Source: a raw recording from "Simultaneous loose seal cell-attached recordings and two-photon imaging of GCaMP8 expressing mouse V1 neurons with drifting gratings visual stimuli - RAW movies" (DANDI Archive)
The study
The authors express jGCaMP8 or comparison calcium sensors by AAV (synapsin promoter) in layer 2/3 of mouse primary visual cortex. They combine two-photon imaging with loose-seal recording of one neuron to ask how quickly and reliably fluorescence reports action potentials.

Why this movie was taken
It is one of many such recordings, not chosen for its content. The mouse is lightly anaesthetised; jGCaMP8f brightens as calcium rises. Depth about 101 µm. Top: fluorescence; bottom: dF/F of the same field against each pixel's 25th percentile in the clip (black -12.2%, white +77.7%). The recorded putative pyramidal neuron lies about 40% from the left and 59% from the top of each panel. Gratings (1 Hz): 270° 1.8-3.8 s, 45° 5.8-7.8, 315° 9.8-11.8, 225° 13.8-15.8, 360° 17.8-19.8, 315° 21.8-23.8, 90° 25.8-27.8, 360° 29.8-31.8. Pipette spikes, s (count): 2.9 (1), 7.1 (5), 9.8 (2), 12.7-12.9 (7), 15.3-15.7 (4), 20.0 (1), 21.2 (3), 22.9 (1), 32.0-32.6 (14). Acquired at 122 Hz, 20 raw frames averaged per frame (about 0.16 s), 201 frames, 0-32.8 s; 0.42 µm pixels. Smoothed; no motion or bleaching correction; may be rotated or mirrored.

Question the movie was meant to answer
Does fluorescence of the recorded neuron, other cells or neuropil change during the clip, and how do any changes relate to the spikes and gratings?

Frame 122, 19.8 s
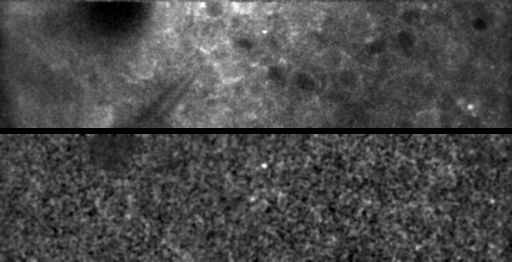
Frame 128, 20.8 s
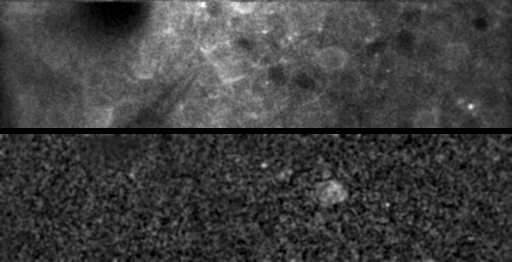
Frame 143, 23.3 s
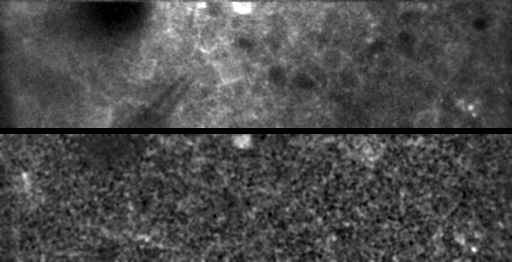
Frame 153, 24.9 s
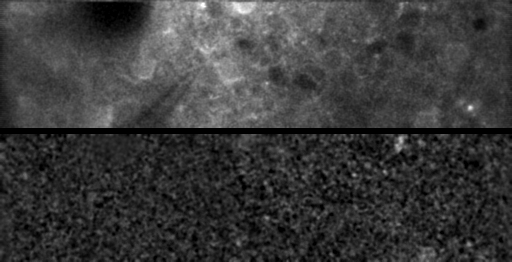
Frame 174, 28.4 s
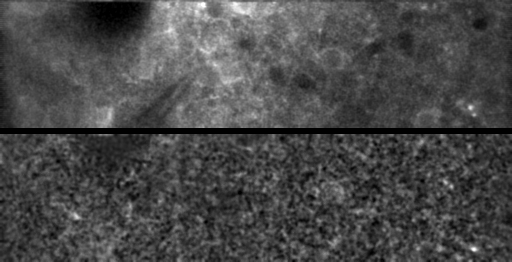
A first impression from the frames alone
Recorded neuron is silent through both 360° gratings, then fires about 0.2 s after each ends. Background spike times: no spikes at 17.8-19.8 or 29.8-31.8 s, then one at 20.0 s and fourteen from 32.0 s. Both follow offset by about 0.2 s. Frames: the first leaves no distinct somatic rise, while the second drives dF/F beyond the display limit. The notes suggested an offset response only for the second. Inference: this could be an offset response or rebound after suppression by a non-preferred orientation, while fine processes nearby are active at 360°. The size difference (1 versus 14 spikes) and firing in other gaps make it uncertain.

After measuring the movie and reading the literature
Two post-grating spike events, cause undecided
One visual-cortex neuron stayed silent during both showings of the same moving grating and fired about 0.2 s after each ended (1 spike, then 14), but two unequal trials in a cell that also fires unprompted cannot show that the grating's end caused it, and coincidence is the likelier reading.

Two tests this claim needs could not be run: more 360° trials from the same cell, and a direct measure of inhibition. What is seen is narrow. In 2 of 2 trials, in one cell, the neuron is silent during 360° and spikes about 0.2 s later, once and then fourteen times. Calcium shows the second event strongly (32.5 robust SD) and the first not distinctly (1.3 SD), as expected for one spike: single spikes rise only 0.036-0.044 here.

Processing did not make the pattern: the spikes come from the pipette, and shifts, splicing and clipping are negligible. Averaging to 0.16 s does weaken single-spike detection. Excerpting matters more: the clip holds 4020 of 19520 frames, only two 360° trials, and ends during the second event.

Is the grating's end the cause? Silence is common: 3 of 8 gratings are silent, and random events leave both 360° gratings empty 31% of the time. Two of nine events lie in blanks away from offsets. None of the other six offsets has an event at 0.05-0.45 s, and over five pyramidal cells 3 of 22 events fall in that window, with 2.1 expected. Matched latencies alone arise in 7-19% of simulations.

Some results go against coincidence. Requiring silence and matched latency within a second, for either repeated direction, gives 1.0% with uniform events and 6.2% with shifted real trains. The original pattern with its post hoc window gives 0.4-1.2%. Another pyramidal cell fires two spikes just after a 315° offset. Whole-field change at offset is higher for 360° than for other directions in 4 of 4 movies, though P is below 0.05 in only one, uncorrected, and in three it is still a fall.

Rebound from inhibition is weaker still. Spikes during 45° and 225° suggest a preferred axis, but only from single trials; 90°, equally far from it, is silent without an offset event; and no somatic dip appears during 360°, though calcium would barely show one. In other cells the pattern is clear in 0 of 6 360° trials.

The paper passages read describe mean-grey blanks and no offset analysis; pipette current, used in a small subset, is not excluded. The nearest opened paper, PMC4537103, shows late L2/3 spikes after brief flashed gratings in awake mice. All that is left as new is one cell's two-trial coincidence. I put coincidence at about 65% and an offset response of this cell at about 28%, including rebound at about 8%.

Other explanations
(1) Offset response of this one cell, any mechanism: about 28%. For: 2 of 2 trials at equal latency; the matched-silence test above. Also for, weakly: the field's change from the last 0.5 s of the grating to 0.1-0.7 s after it is higher for 360° than for other directions in 4 of 4 movies (+0.009 v -0.009; -0.053 v -0.067; 0.062 v -0.002; -0.029 v -0.151; permutation P 0.43, 0.21, 0.12, 0.04), though it is still a fall in 3 of 4 and may only mean weaker grating responses to 360°. Against: 1 v 14 spikes; 0 of 6 other offsets. Active-spot onsets after the two 360° offsets are 0 and 3 (one is this soma) against 4 after one 315° offset. (2) Rebound after inhibition, included in (1): about 8%. For: spikes during 45° (5) and 225° (4), one axis (single trials, inference). Against: 90°, as far from that axis as 360°, is silent with no offset event; no soma dip during 360° (median -0.003 and 0.011 v -0.008 and 0.002 before), a weak test of inhibition. 315° (orthogonal) has no offset event, but it is not cleanly silent. (3) Network up-state: about 4%. Rest of field at the 56th percentile at 32.0 s and 69th at 20.0 s. (4) Current through the pipette: about 2-3%; used in a small subset of recordings, not stated for this one. (5) Motion, splicing, saturation, neuropil: below 1%.

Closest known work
Nearest: PMC4537103 (opened in part): cell-attached and whole-cell V1 L2/3 recordings in awake mice show late spikes and depolarization 0.4-2 s after a 17-50 ms grating flash, orientation selective. Same: L2/3 spikes after the grating is gone. Differs: awake, brief flash, later, 80-200 trials. PMC12369306 (opened in part): post-inhibitory rebound spikes in anaesthetised mouse V1 pyramidal cells after optogenetic interneuron activation. Same: region, anaesthetised state. Differs: light-imposed inhibition, isoflurane. PMC11039481 (opened in part): gratings in mouse V1; passages found analyse no offset response. PMC9072422 (abstract): ON/OFF luminance domains; here the blank has mean luminance. PMC8060029 (abstract): paired spikes and GCaMP6. Left as new: only one cell's two-trial post-360° coincidence after a 2-s drifting grating, cause unshown.

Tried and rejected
Rejected: motion, duplicated frames, saturation, neuropil contamination. Not supported: field-wide up-state at either event; a consistent offset burst in active spots, although some offsets are followed by several (7 after 90° in rec_15986819, 6 after 315° in rec_15986852, 4 after 315° here). Not rejected: whole-field change at offset is higher for 360° than other directions in 4 of 4 movies, one at P = 0.04, uncorrected. Whole-field signal here, soma included, is also higher 0.1-0.7 s after both 360° gratings (0.047, 0.038) than during them (0.030, 0.028), but also after 45°, 90° and one 315°. Corrected soma is slightly above its pre-grating level after the first 360° offset (0.029 v -0.008), as it is after several other gratings. No dip during 360°, a weak test. Right-hand neighbour: one event, 13.12 s, none after 360°. Literature searches gave no direct match; open titles and abstracts only.

